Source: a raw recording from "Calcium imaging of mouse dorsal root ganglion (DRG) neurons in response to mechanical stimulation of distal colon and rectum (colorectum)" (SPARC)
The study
The authors record sensory neurons in mouse dorsal root ganglia (DRGs, T12 to S1) kept ex vivo and still connected to the distal colon and rectum, to characterise responses to mechanical and chemical stimuli and where the responding neurons lie.

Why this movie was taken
It is one of many recordings across ganglia and stimuli, not chosen for its content. It shows the L2 DRG of a male, 26.4 weeks, zymosan group. VGLUT2-Cre neurons express GCaMP6f (brighter when calcium rises); widefield. The file name suggests graded colorectal distension (probably 15 to 60 mmHg steps); onset times are not recorded. Only a small share of the neurons serve the colon. Top: fluorescence as deposited, reduced in size. Bottom: same field, aligned, each spot's rise over baseline relative to its surroundings (black none, white 4%), lightly smoothed. It hides field-wide changes; movement, focus shifts or debris can light it up, and rings or crescents during shifts are probably dust. 175 frames, one in 12 of 2100, span about 35 s (timed from this mouse's other recordings), so brief events can be missed. Scale unknown.

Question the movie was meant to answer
Do any neurons in this ganglion change their calcium signal during the recording, and if so which, when and how?

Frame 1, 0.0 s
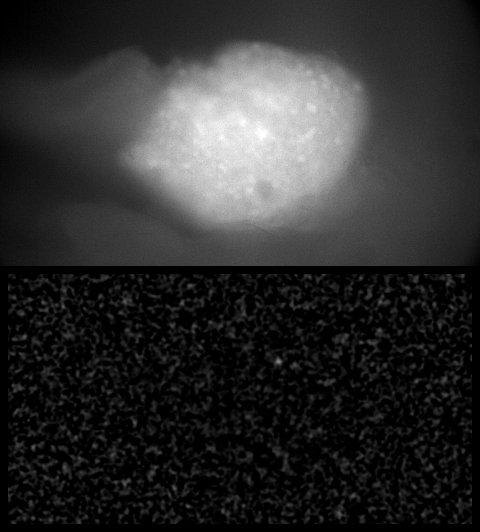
The L2 ganglion is an oval cluster of sensory cell bodies, still joined to the nerve trunk that appears as a dimmer band leaving one end. Each neuron sends one axon branch to the periphery and one toward the spinal cord. When stretch opens mechanosensitive channels in an ending in the colon wall, spikes travel up the axon and can invade the soma, where voltage-gated calcium channels open and GCaMP6f brightens within a fraction of a second, then fades over a second or so as calcium is pumped out and stored. VGLUT2-Cre covers most glutamatergic afferents, so labelled cells far outnumber those serving the colon, and distension should recruit only a few. Earlier zymosan, which inflames the colon in other work, may have sensitised some of them.

At this moment the ganglion is essentially at rest. Its scattered bright somata, over haze from deeper cells, reflect resting calcium and how much sensor each cell holds, so brightness alone does not mean firing. Against baseline, almost the whole ganglion matches the noise outside it. One soma-sized spot in the upper, central part is slightly raised, with a fainter neighbour: possibly a neuron with ongoing activity or calcium still falling, but one frame cannot separate that from noise or slight movement.

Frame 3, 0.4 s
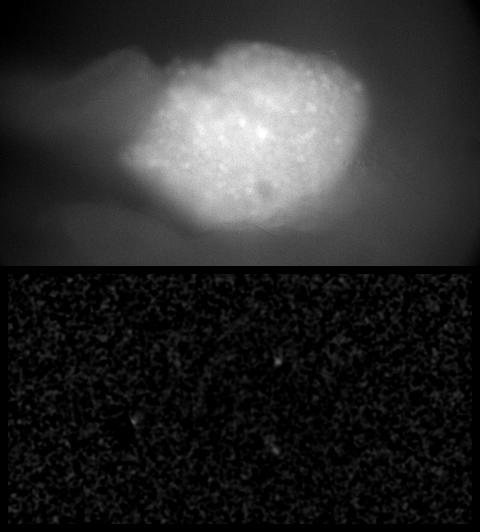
The ganglion stays close to rest, with no recruitment of neurons over these 0.4 s. The raised soma-sized spot in the upper, central part holds its place and roughly its strength in all three frames, so it is unlikely to be single-frame noise. If it is a neuron, its calcium is held up by ongoing spiking or is still clearing from an earlier burst. Without a visible rise or clear fall, a small focus offset remains possible. Its faint neighbour does not persist, so that was probably noise.

Two other weak signals appear, but neither is convincing firing. At the pointed end by the nerve trunk, a wedge lights up against a darkened patch by 0.2 s and persists, as expected if the bright ganglion edge shifted slightly over dimmer tissue. A fainter spot at 0.4 s lies beside the dark round patch in the lower ganglion, where a small shift could also mimic a rise; a neuron beginning to respond there cannot be excluded.

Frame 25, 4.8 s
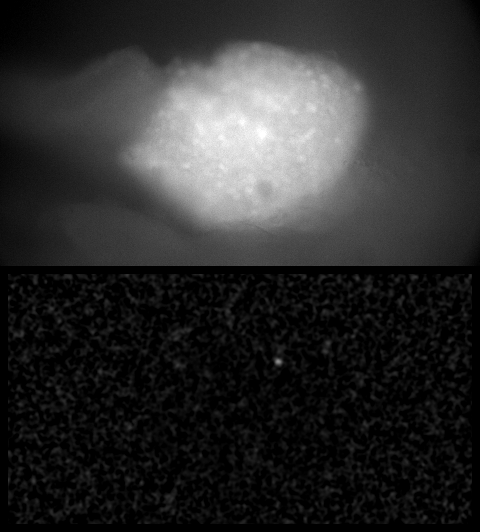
One neuron in the upper, central ganglion is probably active. Its soma-sized signal nearly sinks into the noise at 1.2 s, climbs again by 1.8 s, stays high from about 2.6 to 4.0 s and is slightly weaker at 4.8 s. The renewed rise makes simple clearance from an earlier burst, or a fixed focus offset, less likely. GCaMP6f signals usually fade within a second or so, so the lasting elevation suggests that repeated spikes keep calcium entering the soma about as fast as it is removed. The change is only a few percent, so a local focus drift is not fully excluded.

No other neuron joins it convincingly. The wedge near the nerve trunk and the elongated signal beside the dark patch come and go without building, which favours small tissue shifts over firing. A lone active cell could be a sensitive colonic afferent or a spontaneously firing one; without a stimulus time, these cannot be separated.

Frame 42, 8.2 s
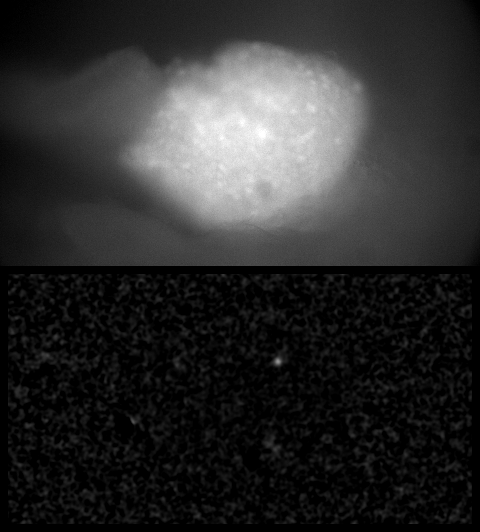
The single neuron in the upper, central ganglion keeps its calcium raised and loads it further, probably because its spiking speeds up. Its signal recovers from the dip at 4.8 s, climbs to its strongest at about 7.4 s, roughly 3.7% over its surroundings against 2.5% at the dip, and has begun to weaken by 8.2 s. Counting from about 2.6 s, the elevation has lasted more than 5 s. In other ganglia of this kind, a single spike raises somatic GCaMP6f by about 3% and the signal is gone in 1 to 2 s (PMC6513768), so repeated spikes must keep replacing the calcium being cleared. A slowly adapting afferent under steady stretch would fit, and so would a spontaneously active cell. The rise and dip, with the soma fixed in place, make a slow focus drift less likely.

No second neuron is convincingly recruited. At 8.2 s the thin wedge at the pointed end and a faint patch beside the dark area return together, at two edges prone to motion artefact, and the ganglion sits very slightly nearer the nerve trunk from about 7.8 s. A small tissue shift is therefore likelier than firing there.

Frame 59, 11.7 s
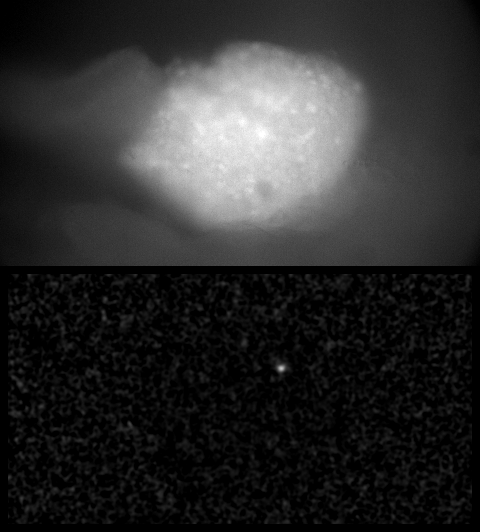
The first neuron's calcium falls back toward baseline while a second, adjacent neuron becomes active before the first has finished fading. The first soma drops to about half by 9.1 s and to a weak remainder by 10.3 s, a fall gradual enough to suggest that its firing slowed or stopped and clearance outpaced entry. The second signal starts near 10.1 s, about one soma's width away on the side toward the lower ganglion. At 10.5 s the two stand side by side at similar strength, and by 11.5 s the second is strong, at about 4%, while the first still shows a weak remainder.

Two separate peaks at the same moment mean two cells, not one soma moving in depth. Their overlap also argues against a clean handover. The second soma takes about 1.5 s to load, which suits a train of spikes rather than one.

At about 11 s, paired light and dark patches by the dark area indicate a tissue shift, but they fade while the new signal persists, which makes firing likelier. The two cells could be afferents with different thresholds, or unrelated spontaneous firing. No wider recruitment is visible.

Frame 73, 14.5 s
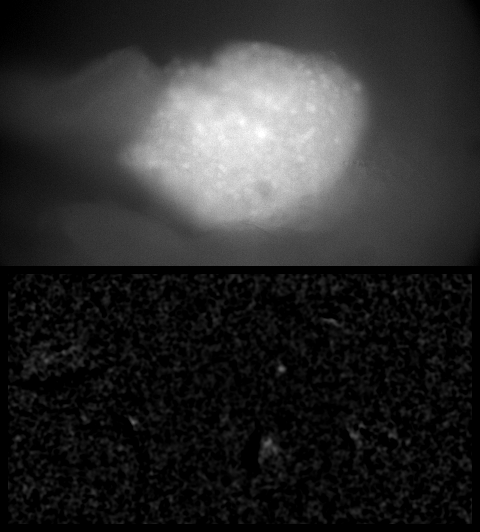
The second neuron keeps its calcium raised for about 3 s, so it is probably firing repeatedly rather than once, and the first neuron weakly resumes beside it. The second soma is strongest at 11.5 to 12.1 s, falls to about three quarters by 12.9 s, recovers slightly at 13.3 s and then weakens again. Such a slow, uneven decline suits a firing rate that falls after onset, with calcium removal gradually overtaking entry. At 13.3 to 13.7 s a second, fainter peak stands clear of the noise at the first neuron's place, roughly a third as strong as its neighbour, so that cell probably fires a few more spikes. The usual motion-prone edges are mostly quiet from 12.1 to 14.1 s, so tissue movement is a less likely cause of either signal.

From about 14.3 s the ganglion shifts slightly toward the nerve trunk. By 14.5 s light beside dark at the round patch, thin streaks at the ganglion margins and a diffuse rise over the trunk appear together, which is not how separate somata would fire. A pull on the nerve from the colon, by contraction or by a step in its filling pressure, is one possible cause. The second neuron's dimming in this frame may be partly due to that shift.

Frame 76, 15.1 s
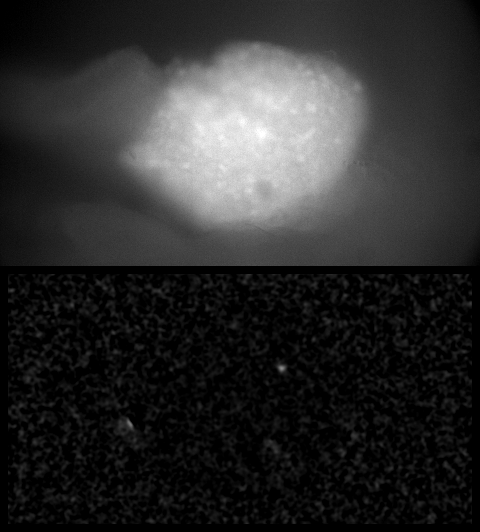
The second neuron keeps its calcium raised while the ganglion is pulled slightly toward the nerve trunk, which strengthens the case that it is firing. Its compact signal stays in place, dips to its weakest at 14.5 to 14.7 s, when the shift peaks, and starts to climb again by 15.1 s. The trunk's paired light and dark bands weaken by 14.9 s and are gone by 15.1 s, and the contrast at the round patch fades too, while the neuron strengthens. A signal made by that local distortion should have faded with it. The elevation has now lasted more than 4 s, so repeated spikes are probably still replacing the calcium being cleared.

The ganglion itself does not return fully. About half of the displacement is still present at 15.1 s, so the pull eases rather than ends, and the fading bands reflect the trunk and ganglion settling against each other, not axons firing. At the pointed end a sharp sliver with a faint halo strengthens by 14.9 s and persists. It is narrower than a soma and lies where a thin dark streak, probably dust, crosses the bright edge, so displacement is likelier than a third active neuron. The first neuron is near the noise.

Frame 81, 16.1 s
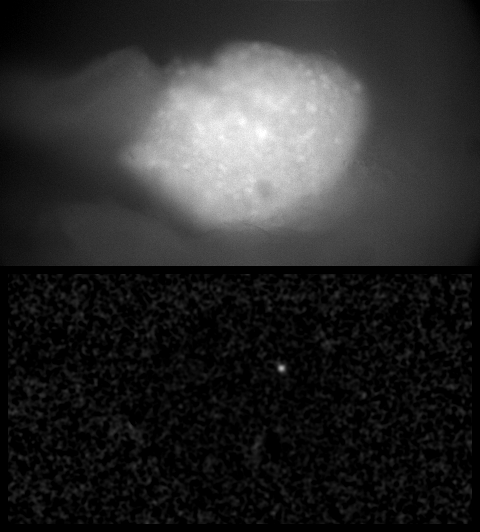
The second neuron loads calcium again, probably because its firing speeds up. Its soma signal climbs steadily through this second and has almost doubled since its low at 14.6 s, from about 2% to nearly 4%, close to its first peak. The elevation has now lasted more than 5 s. Simple adaptation toward silence no longer fits; continued spiking with a renewed burst does. The climb began within about half a second of the tissue shift at 14.3 s, and the ganglion is still held slightly toward the trunk. The same pull could therefore have excited the cell, but with one coincidence chance is as likely.

The first neuron also re-emerges weakly at 15.3 to 15.9 s as a separate faint peak, so a few spikes there are probable.

The sliver at the pointed end holds until about 15.5 s, then fades almost completely by 16.1 s while the neuron does not. This supports local tissue settling there rather than a third firing cell.

A faint spot appears at 15.5 s among the bright somata near the ganglion's far upper margin and is weaker and more diffuse by 16.1 s. A small local displacement is likelier than firing, though weak activity remains possible.

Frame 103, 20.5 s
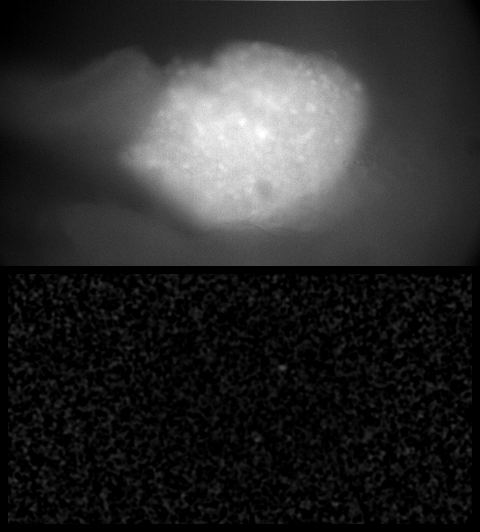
The second neuron's calcium falls most of the way back to baseline, probably because its firing slows or stops and removal overtakes entry. Its soma signal stays strong to about 17.7 s, is at half its peak by about 18.7 s, then lingers weakly to 20.5 s. The clear elevation therefore lasted nearly 8 s. The weak remainder could be sparse spiking, slow late clearance or a small focus offset.

The first neuron fires weakly again beside it. From 16.9 to 17.7 s it forms a separate peak at its original place, about 40% as strong as its neighbour, and then fades by 18.9 s, at about the same time. The two adjacent cells thus wane together, which could mean shared drive or coincidence.

The ganglion stays slightly displaced toward the trunk until about 18.9 s and then eases back, so the pull that began at 14.3 s was held for about 4.5 s. The neuron's fall starts about a second before that release, so movement does not explain it; adaptation, or the end of a spontaneous bout, would fit. No new neuron is convincingly recruited.

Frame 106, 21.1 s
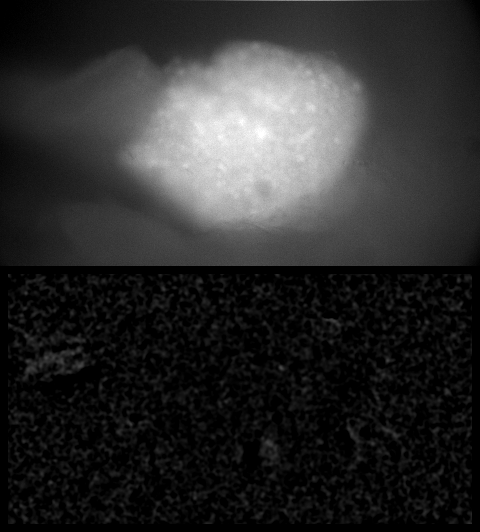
The ganglion and nerve are pulled again, further than before, and no new neuron convincingly fires. From about 20.6 s the resting somata move together toward the trunk, two to three times as far as at 14.3 s. Faint spots appear at the pointed end and beside the dark patch at 20.7 s, a diffuse rise spreads along the trunk with a dark band on one side by 20.9 s, and light beside dark at the round patch and thin streaks near the far margins join it at 21.1 s. Axons firing together would not also displace the somata.

This pull comes 6.3 s after the last one, which was held for about 4.5 s, released, and is now repeated more strongly. In similar preparations from other work the colon is distended at 15, 30, 45 and 60 mmHg for 5 s each (PMC6513768), so a rising series of pressure steps tugging the nerve is the likeliest cause, though colonic contraction would also fit and no pressure trace is available.

The second neuron's weak remainder sinks further, consistent with calcium nearing baseline, although the movement may hide some of it. The first neuron stays quiet. The stronger pull does not visibly re-excite either.

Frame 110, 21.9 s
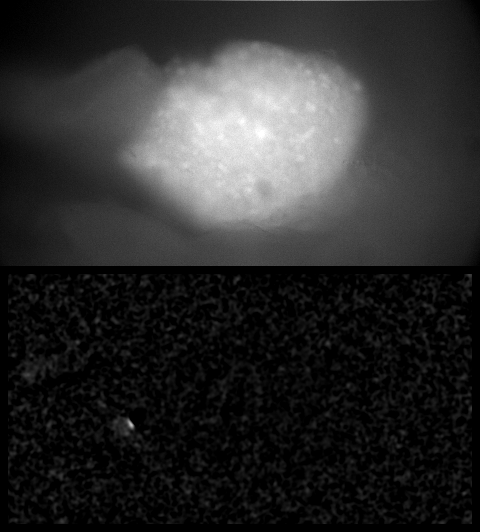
The ganglion is held in its displaced position, and no new neuron convincingly fires. The resting somata stay shifted toward the trunk throughout, so the pull continues, while the local distortion eases: the light-dark contrast at the round patch is strongest at 21.1 to 21.3 s and nearly gone by 21.7 s, and the trunk's diffuse rise fades more slowly and is still faint at 21.9 s. The tissue therefore seems to stretch first and then settle into the new position.

The pointed end lights up abruptly at 21.3 s and stays bright, with a sharp sliver, a soma-sized halo and a darkened area on the opposite side. The same order, trunk and patch first and then this sliver, followed the 14.5 s shift. The bright edge moving beneath the dark streak there, probably dust, therefore explains it better than calcium entry. A neuron firing within the halo cannot be excluded, but it would have to coincide with both shifts.

The second neuron's faint remainder is at the noise from 21.3 s, consistent with calcium back near baseline after firing stopped. The first neuron remains quiet, so a pull held this strongly recruits neither.

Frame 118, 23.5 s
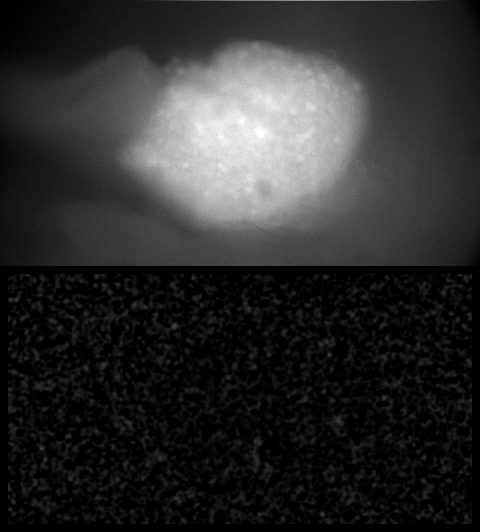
The ganglion stays pulled toward the trunk, and a third neuron may be starting to load calcium near the far upper margin. A tiny, sharp signal appears there from about 22.7 s and is still barely above the noise at 23.5 s, so it needs to grow to count as firing. A broader weak signal nearer the lower far margin emerges from about 23.1 s and is clearer than the noise by 23.3 s. It is wider than the other cells' signals, so displaced tissue is as likely as a weakly active neuron.

The local distortion fades: the trunk's diffuse rise, with its dark band alongside, is gone by 23.3 s, and the signal at the pointed end stays clear to 22.9 s and is almost lost by 23.5 s. A fade this quick could also be calcium clearing from a soma, so its speed does not settle the cause. The resting somata have not moved back, so this is the tissue settling within a pull that continues, not the end of the pull.

Contrast on one side of the dark round patch at 22.5 s and on the other at 23.3 to 23.5 s suits small residual movement. Both earlier neurons stay quiet, so this pull did not visibly restart their firing.

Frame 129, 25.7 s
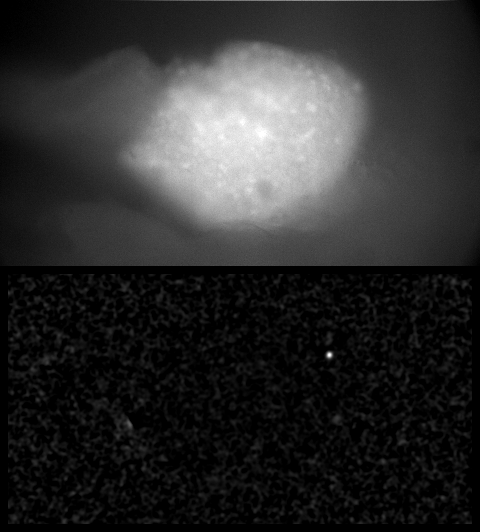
A third neuron fires among the bright somata near the far upper margin. Its small signal grows slowly through 23.9 to 24.9 s, steepens from about 25.1 s and peaks near 25.5 s at about 5%, the sharpest rise so far, in the same place throughout. Two seconds of slow loading followed by a half-second surge suggests sparse spikes giving way to a faster train. The neighbouring resting somata do not light up with it, which argues against a general focus change. The spot is small and very sharp, so a very local shift or a speck is not fully excluded.

The ganglion springs back from the trunk at about 25.4 s, ending a pull held for nearly 5 s. The neuron was already rising before this and stays high after it, so the release did not create the signal. The broad weak signal nearer the lower far margin, by contrast, lasts until about 25.3 s and drops as the tissue returns, so it was probably displacement rather than firing.

At the pointed end the sliver returns weakly at 25.3 s and is clearer by 25.7 s, as expected from that return movement. The first two neurons stay quiet, so there is no broad recruitment.

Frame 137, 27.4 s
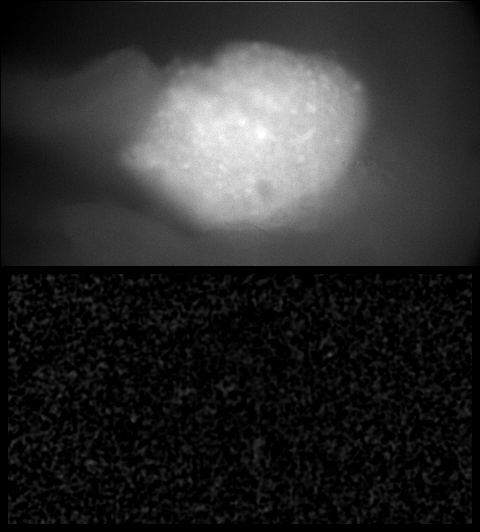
The third neuron's calcium falls back to near baseline, probably because its spike train has ended and removal now outpaces entry. Its spot among the bright somata near the far upper margin stays strong to about 26.2 s, falls by half by 26.8 s and is barely above noise by 27.4 s. It spent just under 2 s above half its peak, after a slow foot, and a fall lasting a little over a second suits GCaMP6f after a brief burst. This is much shorter than the second neuron's elevation of nearly 8 s, so the cell may adapt faster or have fired spontaneously. Its peak straddled the release of the pull at 25.4 s, so it did not follow the period of stretch.

The sliver at the pointed end vanishes by 26.4 s, returns at 26.6 to 26.8 s and goes again, whereas the neuron declines steadily while the resting somata hold still. That separation favours firing over tissue movement, although a speck or very local shift remains possible.

From about 27.2 s the ganglion starts to move toward the trunk again, which may distort the last part of the fade. The first two neurons stay quiet.

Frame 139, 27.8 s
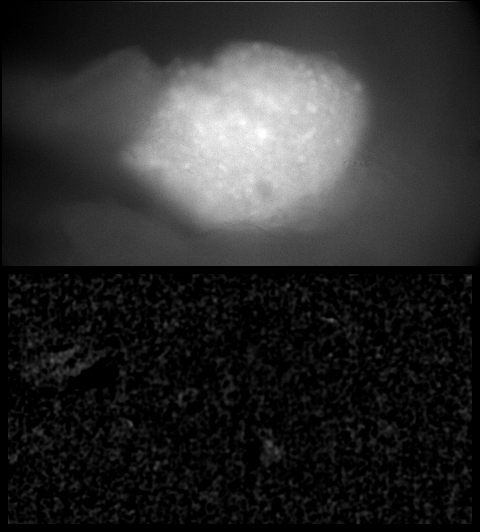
The nerve trunk and ganglion are pulled a third clear time, much further than before, and no new neuron convincingly fires. Within about 0.4 s of 27.2 s the resting somata move toward the trunk by roughly a quarter of a soma's width, about three times as far as at 20.6 s. At 27.6 s a faint rise appears over the trunk with a dark band alongside it. By 27.8 s this pair is stronger, joined by light beside dark at the round patch and a thin streak near the upper far margin, as displaced tissue would produce.

The pulls began at 14.3, 20.6 and 27.2 s, each larger than the last, and the first two were held for about 4.5 to 5 s before release. That pattern matches a rising series of 5 s distension steps, the protocol used in similar recordings (PMC6513768), better than rhythmic contraction or bath flow. The barely detectable offset from 7.8 to 12.3 s would fit as the weakest step. No pressure trace confirms this.

The third neuron stays barely above noise, consistent with the end of calcium clearance. The first two remain quiet, so even the strongest pull does not visibly trigger them at its onset.

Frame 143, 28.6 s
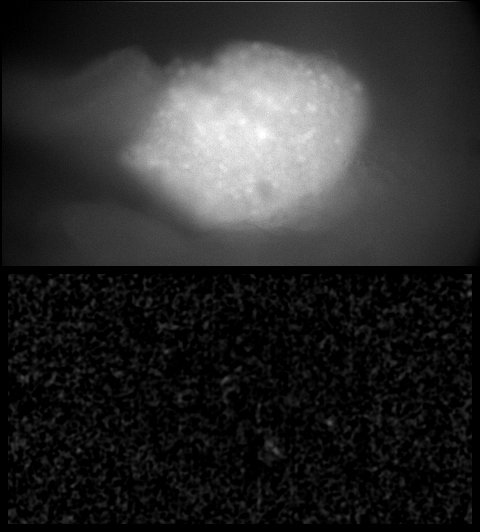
The third pull is held at full displacement, and a fourth neuron may begin to load calcium. The resting somata stay shifted toward the trunk for the whole interval, although the local signs of distortion fade: the trunk's light-dark pair stays strong to 28.0 s and is gone by 28.4 s, and the sliver at the pointed end peaks at 28.0 s and fades with it. Contrast at the dark patch is strongest at 28.0 to 28.2 s and then lingers. As with the earlier pulls, the tissue settles into a new position rather than springing back.

A small spot nearer the lower far margin starts to rise at about 28.2 s, a second after the pull began, and is clear by 28.6 s. Its delay and steady growth suit calcium entering a soma, because a signal made by displacement should have stepped up with the tissue. It could be an afferent excited by the strongest stretch or a cell firing by chance, and residual displacement is not yet excluded.

The third neuron is at the noise by about 28.4 s, consistent with calcium back at baseline, and the first two stay quiet.

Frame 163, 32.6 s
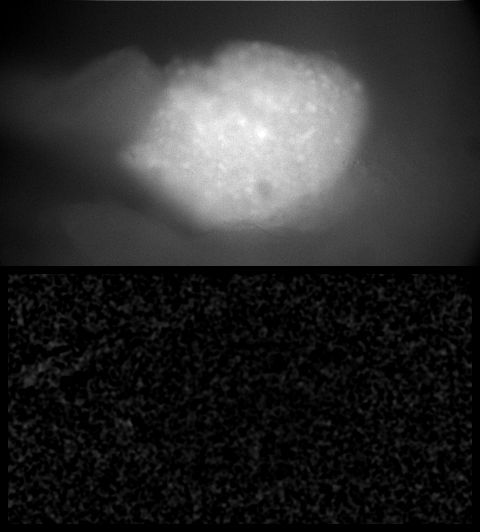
A fourth neuron, near the lower far margin of the ganglion, fires a short spike train and then falls nearly silent. Its signal strengthens sharply by 29.2 s, peaks near 29.9 s at about 5%, is at half by about 31 s and lingers only just above the noise from 31.7 to 32.6 s. A rise of under 2 s with a slower fall suits calcium entering during spikes and then being cleared, much like the third neuron's brief response. The broader signal that faded by 25.3 s lay more than a soma's width away, so it was probably not this cell.

The ganglion stays pulled toward the trunk until about 32.1 s and then springs back within a few tenths of a second, ending a hold of nearly 5 s. The faint central crescents, probably dust, last exactly as long as the pull, whereas this spot rises and falls within it. Firing therefore fits better than displacement. If stretch drove the cell, it adapted about two seconds before release; spontaneous firing would look the same.

The other three neurons stay quiet. The faint rise beside a dark band over the trunk at 32.6 s follows the release, so it is probably the tissue recoiling rather than a new pull.

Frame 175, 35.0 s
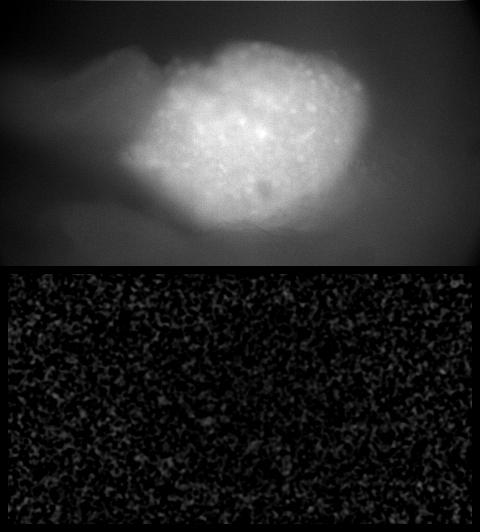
The ganglion ends the recording at rest, with no neuron convincingly firing. The fourth neuron's weak remainder is lost by about 33.3 s, consistent with calcium back at baseline, and the other three stay quiet. The resting somata stay close to their starting position after the release at 32.1 s, and the trunk's faint rise and dark band are gone by 33.0 s, so no further pull begins. A weak sliver at the pointed end appears at 33.4 s, is gone by 33.8 s and returns at 34.6 s, as expected from slight tissue movement. At 35.0 s the grain strengthens outside the ganglion as well as within it, so it is noise rather than activity.

Overall, probably four neurons were active, at staggered times: two adjacent cells with overlapping elevations lasting several seconds, the first flickering weakly while the second was active, then two with brief responses. The three clear pulls on the nerve, each larger and each held for about 5 s, are probably distension steps. None of the four cells responded to successive steps, as a graded stretch afferent should, so spontaneous firing fits most of this activity better, although the second and fourth cells each rose soon after one step.

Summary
Sensory neurons of the L2 ganglion relay spikes from peripheral endings toward the spinal cord. Spikes that invade a soma open calcium channels and brighten GCaMP6f, which fades as calcium is cleared. Most labelled somata stayed at baseline throughout, and probably four were active, at staggered times. The first, in the upper central ganglion, was slightly raised at 0.0 s, climbed to about 3.7% by 7.4 s and faded to a weak remainder by 10.3 s, with faint returns near 13.5, 15.5 and 17 s. An adjacent second cell rose from 10.1 s, overlapping the first, dipped at 14.6 s, climbed again and fell from 17.7 s, with a remainder until about 21 s. A third, near the upper far margin, loaded slowly from about 22.7 s, peaked at 25.5 s and was almost gone by 27.4 s. A fourth, near the lower far margin, rose from 28.2 s, peaked near 29.9 s and was lost by about 33.3 s. The ganglion was pulled toward the nerve trunk at 14.3, 20.6 and 27.2 s, further each time, held for 4.5 to 5 s and released. The ganglion ended at rest.

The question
Yes: probably four neurons changed their calcium, each by about 4 to 5%. The first two are the most convincing, because both are visible side by side at 10.5 s, stay in place and outlast the local tissue distortion. The third and fourth are less certain because their spots are small and sharp, but each rises and falls smoothly while the tissue moves in abrupt steps. The held, growing pulls probably mark rising distension steps, with a barely detectable first one from 7.8 to 12.3 s, although no pressure trace confirms it. Against those times, the first cell was active before any step. The second rose during the weakest step and climbed again just after the next, but stayed silent in the two strongest. The third peaked as the third step was released, and the fourth rose a second after the strongest step and faded before it ended. In other work, low-threshold colonic afferents respond at every pressure and high-threshold ones at every noxious pressure (PMC6513768). None of these cells does that, except that the fourth could have a very high threshold. Spontaneous firing therefore fits most of them better. Brief events may have been missed.

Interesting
1. The first and second neurons lie one soma apart, overlapped near 10.5 s, and the first flickered weakly while the second was active. Shared drive or coupling through satellite glia could link them; in other work gap junctions mediate neuron-to-neuron interactions in mouse ganglia, more so after inflammation (PMC9916822). Chance remains possible. Confidence is high that these are two cells and low for any link. Repeated recordings, then gap-junction block, would test it.

2. The first two cells stayed raised for about 8 s, whereas the third and fourth spent only about 2 to 2.5 s above half their peak. A single spike's signal is gone in 1 to 2 s (PMC6513768), so the long elevations need repeated spiking. None of the four positions was active in three other recordings of this ganglion, one of them distension, which weakens the case for reproducible stretch responses, although focus may differ. Confidence is high for the durations and low for any afferent class. Repeating the same distension at the same focus would test it.

3. The trunk and ganglion were pulled in a rising staircase about every 6.5 s. The same staircase appears in two other distension recordings of this mouse, one in this ganglion and one in S1, but not in two shear recordings of this ganglion. Pressure steps tugging the nerve are therefore likelier than bath flow or spontaneous contraction. Confidence is high for the movement and moderate for the cause. A recorded pressure trace, then the same steps after relaxing the colonic muscle, would settle it.

